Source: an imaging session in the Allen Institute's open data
# Inhibitory neurons in mouse visual cortex keep reporting a picture that has stopped changing

A mouse learning to detect changes has to wait, and in the first stage of training it waits in front of motionless stripes. One might expect visual cortex to signal each change and then lose interest. The inhibitory neurons of this mouse did not. After a burst lasting about a second, they settled into a pattern specific to the grating on the screen and held it for at least 30 seconds. The pattern distinguished even gratings of the same orientation, a difference that had no bearing on reward. Turning one grating upside down was enough to move two sets of interneurons in opposite directions, and to keep them there.

## The circuit and the task

The upper layers of primary visual cortex contain several families of inhibitory cells. Broadly, parvalbumin cells inhibit the cell bodies of excitatory neurons, and somatostatin cells inhibit their dendrites. VIP cells and somatostatin cells inhibit each other. Neurogliaform cells, common near the surface, supply slow, diffuse inhibition. Here the calcium indicator jGCaMP8s was targeted to inhibitory neurons of every family, so they were seen together but could not be named.

The recording followed 855 cell bodies for an hour, about 11 times a second, in eight planes 35 to 295 µm deep and 400 µm wide. Activity is given as fluorescence above baseline (ΔF/F), and differences as percentage points of it, with standard errors after ±.

The head-fixed mouse, a five-month-old female, faced a full-screen static grating, the opening stage of a standard training sequence (Garrett et al., 2020, eLife). The grating switched between two orientations, by convention vertical and horizontal, 242 times, standing for 7 to 69 s in between (median 10 s). A lick within about a second of a switch earned water, and licking too early postponed the switch. Each orientation came in two versions, A and B, half a turn apart. They presumably differed in where the light and dark bars fell; the pictures themselves were not available.

For 47 minutes the mouse worked. It answered 126 of 160 changes (79%) with a median delay of 0.5 s, where its habitual guessing would have caught about 25%. Then it quit. It answered none of the remaining 77 changes, though it drank the seven free rewards among them, and it mostly sat still. The same cells were therefore seen with and without task performance.

## 1. The cells hold the identity of a motionless grating

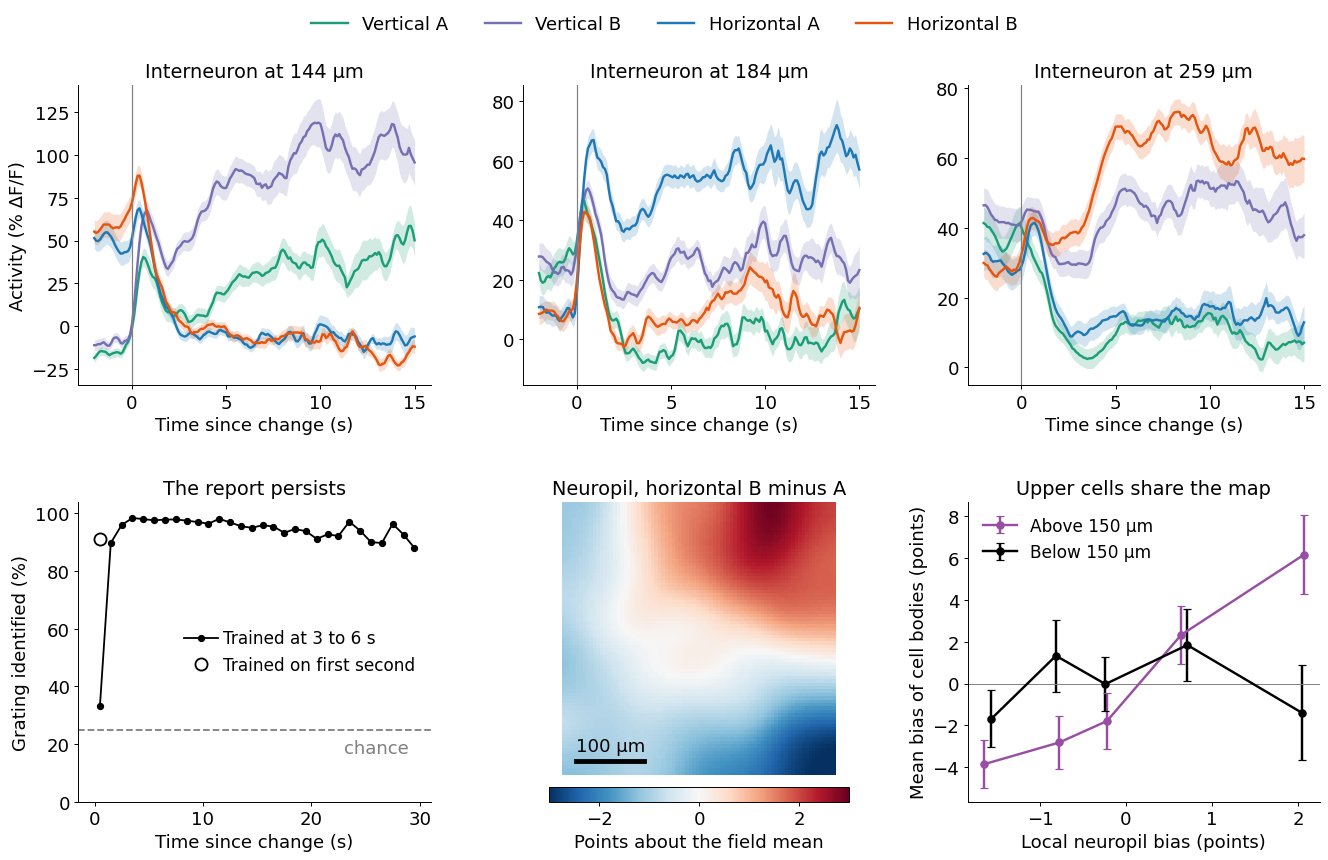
*Top: three of the most selective cells, averaged by grating. Bottom left: how often one second of population activity identified the grating, on trials not used to train the readout. The first second is informative too (open circle), but its pattern differs from the later one. Bottom middle and right: the regional bias described in finding 3. Bands and bars are standard errors.*

Three to six seconds after a change, well after the burst, 372 cells (44%) distinguished horizontal from vertical. Of these, 338 were more active under horizontal, largely because of horizontal B. At least as many, 470, distinguished the two horizontal gratings from each other, typically by 14 points. Another comparison, between the two vertical gratings, separated 202 cells. In all, 63% of the interneurons told apart two versions of one orientation. These counts allow for movement, licking, reward and time in the session. Shuffled trials usually yielded no such cells, and more than 30 less than once in a hundred.

Mean activity across the population ranged from 15% under vertical A to 27% under horizontal B. That standing difference is as large as the average response to a change.

The population identified which of the four gratings was present on 98% of trials, against 25% by chance. The same readout was 95% correct 10 to 20 s after the change, and 92% correct at 20 to 30 s, in the 45 gratings that lasted long enough, nearly all with the mouse licking at intervals. Fifty cells picked at random gave 87%. The shallowest plane was the least informative (76%), while every plane from 110 µm down gave 90% or more.

The pattern did not need the task. A readout trained while the mouse worked was 90% correct after it quit. Nor did it need body movement: it was correct in all 75 one-second samples taken after eight or more seconds of stillness. Wheel movement, licking and reward alone identified the grating at chance (23%). Removing the signal shared with surrounding tissue left accuracy at 98%, and stray screen light would not push intermingled cells in opposite directions.

The likely source is continuing input from neurons whose receptive fields lie on a particular bar or edge. Small eye movements, which were not measured, could keep that input fresh. Whatever sustains it, the interneurons were still shaped by the picture when the next change arrived.

## 2. One grating raises a slow group of cells and lowers a fast group

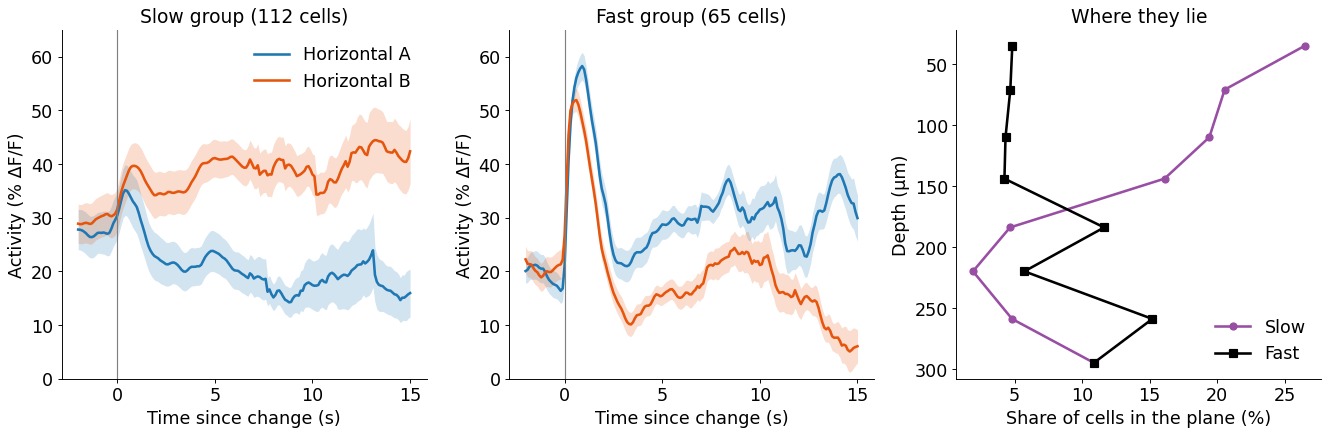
*Two groups, defined only from their fluctuations under vertical gratings, tested on the two horizontal gratings. Right: their share of each plane.*

Sorting cells by their shared fluctuations gave several groups, with two at the extremes. A slow group of 112 cells lay mostly near the surface, at a median depth of 110 µm. Their fluctuations persisted for about 10 s, measured as the time for a smoothed trace's correlation with itself to fall to about a third. They gained 49 points during running but only 4 at a grating change. A fast group of 65 cells lay deeper, at a median of 220 µm. Their fluctuations lasted 1.7 s, and they gained 16 points with running but 29 at a change. The fast group stood fairly well apart, whereas the slow group was the end of a continuum.

Under horizontal B the slow group sat 17 points higher than under horizontal A, and the fast group 12 points lower. Allowing for behaviour and prior activity, the differences were 12 ± 3 and 11 ± 2. The fast group was the real exception, because 78% of all cells were higher under B and the population as a whole rose by 9 points.

The split opened within about 1.5 s and remained at 10 to 15 s. It appeared both before and after the mouse quit, and on trials when the wheel did not move (20 points up, 19 down). Thus cells that look like pure reporters of arousal also took part of their resting level from the picture, although without a record of the pupil an effect of the picture on arousal cannot be excluded.

This resembles a known antagonism. VIP cells favour weak or small stimuli, somatostatin cells favour strong or large ones, and each suppresses the other (Millman et al., 2020, eLife). My guess is that the fast group is rich in somatostatin cells, and that the slow group mixes VIP and neurogliaform cells. One grating might put an edge where it drives the fast cells well. The other might leave them facing the inside of a bar, releasing the slow cells.

Three observations limit that reading. The groups' spontaneous fluctuations were only weakly opposed (correlation −0.1 to −0.2, depending on how the groups are drawn). Reward gave the slow group no extra activation, although it recruits most VIP cells in other experiments (Szadai et al., 2022, eLife). And the size of the fast group's fall depends on subtracting background fluorescence, which itself rose under horizontal B. With no subtraction the group mean barely moved, though 22 of its cells still fell significantly and 14 rose. Subtracting only half of the background restored a clear group fall. The slow group's rise held either way.

## 3. A weak regional map lies beneath large differences between neighbours

The neuropil, the mesh of labelled axons and dendrites between cell bodies, showed a smooth regional bias between the two horizontal gratings. It spanned about 5 points across the field. The map recurred in the first and second halves of the trials (correlation 0.70), and ran through the upper and lower planes alike (0.74). It was already visible within half a second of the change, early for an effect of blood flow.

Cell bodies shared this bias. On average their preference shifted by 1.5 ± 0.4 points for each point in the local neuropil, and by 1.1 even with all background fluorescence subtracted. The relation came from cells above 150 µm, whose mean preference differed by 10 points between the two ends of the map. Deeper cells showed no consistent trend.

Yet the map was small beside the differences between individual cells, whose preferences had a standard deviation of 15 points. It accounted for only about 2% of that variation, so a cell's preference could hardly be predicted from nearby cells (correlation below 0.1). Cells with opposite preferences were intermingled.

Because visual space is mapped across the cortex, the regional bias may be a blurred imprint of the bars, on top of which each cell's type and connections set its own preference. The evidence for a literal imprint is incomplete. The field was too small to show whether the map repeats as stripes would. The map for the vertical pair was less reliable (0.32) and partly followed tissue brightness. Its broad outline also resembled the horizontal map (0.60) instead of crossing it at right angles.

## 4. The burst at a change outlasts the mouse's interest

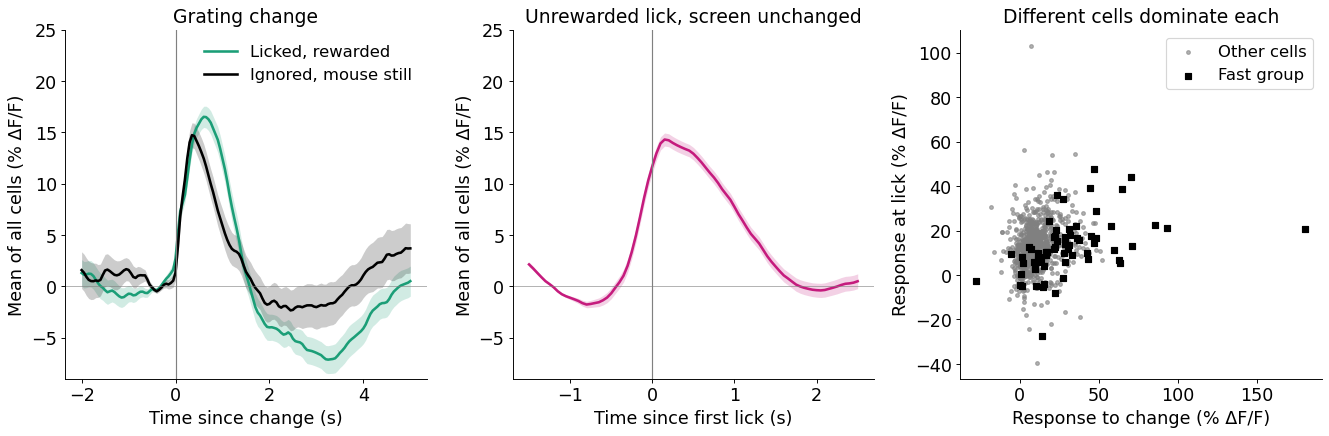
*Left: the mean response to changes that the mouse answered or ignored. Middle: the mean response around licks made with no change on the screen. Right: each cell's response to the two events.*

A change excited 719 cells (84%) and suppressed 32. Activity began to rise within about 50 ms. Over the first 0.7 s it averaged 13.2 ± 0.8 points when the mouse licked and was rewarded. It averaged 12.1 ± 1.1 on 56 ignored changes during which the mouse sat still, most of them after it had quit. Those trials alone showed excitation in 69% of cells.

Acting mainly altered what came next. The burst peaked at 0.6 s on rewarded trials and at 0.35 s on still trials. During drinking it was followed by a dip of about 6 points. The stable average also concealed some redistribution: 154 cells responded more on rewarded trials than after quitting, and 100 responded less, whether because of movement, engagement or time in the session.

The burst was broadly shared. A typical single change lifted 27% of cells clearly above their noise, and the most responsive tenth supplied only 31% of the summed response. Across the hour, a typical cell produced about five large calcium transients a minute, each roughly 80 points high and 1.4 s wide. These probably reflect surges in firing rather than single spikes.

The early burst is best explained as visual drive, shared widely because interneurons pool many excitatory inputs. When this mouse stopped working, its visual cortex was still registering the changes. The failure probably lay in motivation, perhaps satiety.

## 5. A guess comes with as much activity as a real change, in a different pattern

The working mouse often licked when nothing had changed. In 95% of 331 such bouts it also moved the wheel, typically rocking it backward and then forward. During these guesses 744 cells (87%) were excited, and the population rose by 13 points, matching the response to a real change. Activity reached half its peak about 0.1 s before the tongue touched the spout, but about 0.15 s after the wheel movement had reached half of its own.

The two bursts were differently composed. A cell's response to a guess correlated only about 0.2 with its response to a change in the still mouse, although each pattern was highly repeatable (0.97 and 0.88 between alternate trials). Of the 86 cells most responsive to changes, only 15 were among the 86 most responsive to guesses. The fast group strongly favoured real changes. Rewarded changes, which combine a new picture with movement, resembled both patterns (0.6 with guesses, 0.7 with still changes).

The timing and pattern argue against the mouse licking because its cortex had produced a false copy of the change response. The burst more probably accompanies the movement: 48 wheel movements with no lick brought a burst of 18 points in much the same cells (correlation 0.7). It could come from motor or arousal inputs, or from the stripes slipping across the retina, since head-fixed mice move their eyes when they attempt to move their heads (Zahler et al., 2021, eLife). Movement of the brain is an unlikely sole cause, because nearly all cells brightened, in all eight planes, and the signal outlasted the jolt.

## 6. Upper cells lean towards the animal's state, deeper cells towards events

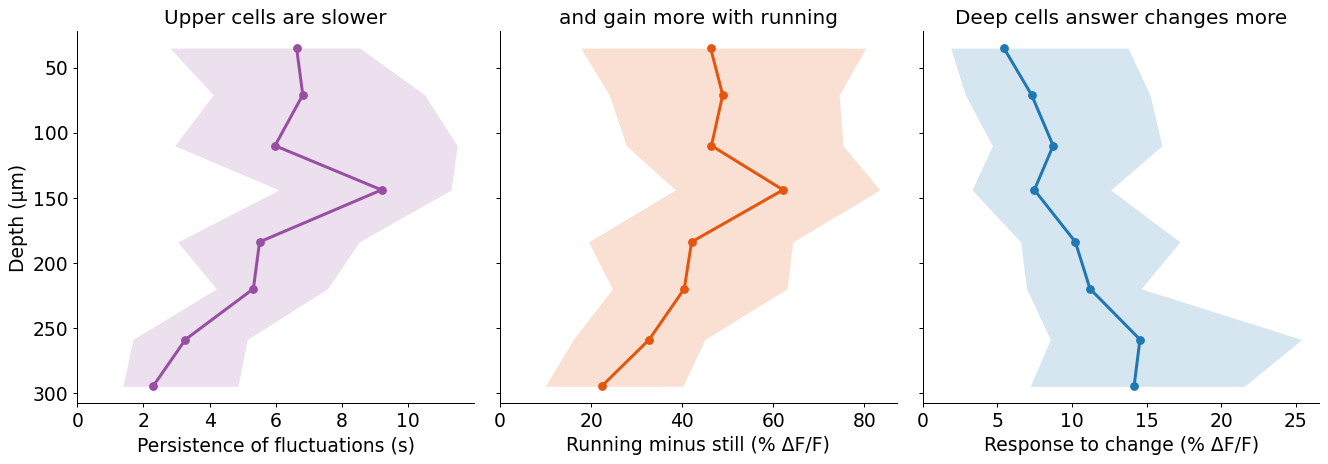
*Medians for each plane; bands cover the middle half of the cells.*

The mouse ran for only 5% of the hour, but running raised activity in 88% of cells and lowered it in 2%. Such broad recruitment during visual stimulation is known (Pakan et al., 2016, eLife). Here it varied with depth. The median cell above 150 µm gained 50 points with running and 7 at a change. The median cell below 250 µm gained 27 and 15.

Fluctuations persisted for 7.3 s in the upper cells and 2.8 s in the deep ones. The contrast survived excluding running (6.4 against 2.1 s) and omitting background subtraction. It also held among similarly noisy cells. Slower calcium clearance in some cell types could nevertheless contribute. The trend was uneven: persistence and running gain both peaked at 144 µm, and every plane held a wide mixture of cells.

Sideways distance mattered little. Cells in one plane correlated at 0.35 when less than 50 µm apart, and still at 0.29 beyond 300 µm. Upper cells averaged 0.33 with one another, while deep cells averaged 0.21 both with one another and with upper cells. The upper network thus behaves like a sheet under a common slow input. That fits evidence that subtypes with more axon in layer 1 are more active during arousal (Bugeon et al., 2022, Nature). A changing mixture of cell types probably makes the gradient.

High activity in this sheet preceded errors. While the mouse was working, upper cells averaged 43% before missed changes and 21% before answered ones. Running explains much of this: the mouse missed 14 of 30 changes that came during or just after a run, and 20 of the other 130. Adding the cells' activity to the mouse's recent behaviour barely improved the prediction of misses. After quitting, the level before misses was an ordinary 19%. The session gives no good evidence that excess inhibition caused the lapses.

## 7. The previous grating leaves a trace that is not a faded copy

Five to six seconds after a switch, the population still revealed which version of the old grating had been present. Accuracy was 89% for the horizontal pair and 74% for the vertical pair, against 50% by chance and about 60% at the upper range of shuffles. At 8 to 9 s it was 82% and a marginal 65%.

Lingering calcium alone should leave a weaker copy of the old pattern. But that pattern had largely vanished after about 2 s for the horizontal pair and 4 to 5 s for the vertical pair, and the later trace bore little relation to it (correlations of about 0.2 or less). Some cells stayed high after a grating that had excited them, while others dropped below their usual level. A mixture of persistence and adaptation, in the cells or their inputs, could produce this.

The length of the wait did not affect the mean burst, which was 13 points after both short and long gratings. The fast group seemed an exception, rising 27 points after gratings shorter than 9 s and 38 after those longer than 20 s. Yet it reached the same level, 47%, in both cases. It had simply started lower after long waits.

## What this session suggests

Interneuron activity in this patch of cortex had at least three components: a brief burst at changes and movements, a slow signal of behavioural state strongest in the upper 150 µm, and a standing pattern set by the picture. The last means that the interval before a change was no neutral baseline. Each new grating met an inhibitory network already configured by the old one.

These are observations from one field in one mouse. The advantage of horizontal B probably depends on where its bars happened to fall, and might reverse a short distance away. Excitatory cells were not recorded, and interneurons also inhibit one another, so the net effect of this activity is unknown. The mouse showed no clear sign of being affected by it: it detected 76% to 81% of changes whichever grating it had been watching.

